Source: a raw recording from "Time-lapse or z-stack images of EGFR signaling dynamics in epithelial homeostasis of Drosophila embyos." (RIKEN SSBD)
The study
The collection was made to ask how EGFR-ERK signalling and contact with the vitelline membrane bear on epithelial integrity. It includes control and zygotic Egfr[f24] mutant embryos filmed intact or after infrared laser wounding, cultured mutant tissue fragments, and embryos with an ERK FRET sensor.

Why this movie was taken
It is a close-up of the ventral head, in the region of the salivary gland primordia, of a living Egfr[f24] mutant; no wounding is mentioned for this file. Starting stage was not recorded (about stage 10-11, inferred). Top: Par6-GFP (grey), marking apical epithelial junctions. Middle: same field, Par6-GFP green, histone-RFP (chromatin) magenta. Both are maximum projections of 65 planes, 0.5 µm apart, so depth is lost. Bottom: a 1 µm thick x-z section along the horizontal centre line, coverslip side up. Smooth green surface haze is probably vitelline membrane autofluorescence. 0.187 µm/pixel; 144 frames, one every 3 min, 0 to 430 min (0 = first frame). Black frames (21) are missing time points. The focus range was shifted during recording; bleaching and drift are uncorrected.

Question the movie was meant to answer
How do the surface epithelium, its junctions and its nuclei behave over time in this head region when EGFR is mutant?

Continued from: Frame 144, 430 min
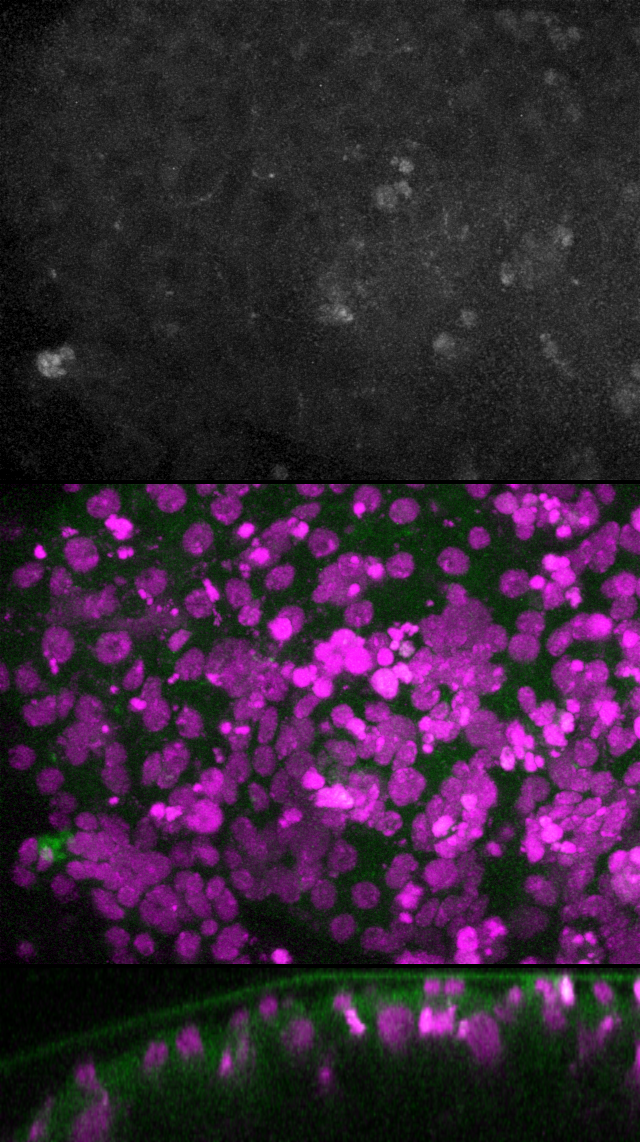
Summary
The ventral head ectoderm begins as one continuous columnar sheet, held together by Par6-GFP-marked junctions just beneath the vitelline membrane (0 min). From 27 to 81 min, two lateral patches narrow their apices one after the other, very probably as salivary placodes driven by actomyosin. Small, round histone-RFP bodies meanwhile multiply along the midline and around the placodes, consistent with apoptosis. Single rounded cells stand above the junctions from 60 min. Between 81 and 99 min clusters of them fill breaks in the junction belt and reach the vitelline membrane, while one placode forms what looks like an invagination pit. By 138 min corpses and rounded cells fill a broad field without junctions.

Surviving epithelium stays polarized, as closed domes at 189 min and a bent, tethered strip at 289 min. Until about 337 min it repeatedly folds, dims and reappears, so several apparent losses were probably folding or obstruction. Bulk movement carries the strip out of view by 364 min. Exposed nuclei, corpse clusters and a few Par6-rich scraps remain at 430 min, with no resealing seen. The sheet therefore opens by apical loss of cells; what drives their exit is not reported.

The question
The movie answers this partly. It clearly shows that the epithelium starts intact (0 min), loses continuity by 99 min and does not visibly reseal. Junctions vanish across the corpse field but persist in surviving pieces, which keep closed apices (189, 289 and 325 min). Elongated nuclei give way to rounded fragments and clusters, while other nuclei remain intact; by 430 min nuclei lie beneath the vitelline membrane without a junction layer. Drift means that late frames show different tissue. The movie cannot show that EGFR loss caused these events, since it has no control and the related films are also mutants, or whether death, tension or junction failure made the cells leave.

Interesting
1. Placode constriction peaks just before the sheet opens, but the first breach is a cluster of apically exiting cells beside a placode, not a tear within it (84 to 99 min). The place and timing are clear; whether placode pull helps the cells leave is a guess. Test: block placode contractility in Egfr mutants, or separately block apoptosis, and compare opening.

2. Surviving epithelium flexes for over two hours, yet no continuous Par6-rich cable borders it (189 to 337 min). Its free margins may fail to assemble a closing purse string, or may be folds. I am fairly sure of the flexing, unsure about the margins. Test: image myosin and F-actin in three dimensions, alongside wounded controls.

3. Histone-RFP bodies lie outside junction-bearing epithelium (189, 304 and 319 min), and late clusters sometimes overlap Par6-GFP (409 to 430 min). Cells seen above the junctions at 60 to 87 min are a likely source, and macrophages may reach them through the opening. The position is well supported in the sections; macrophage identity and engulfment are not. Test: add macrophage and caspase reporters, then remove macrophages.

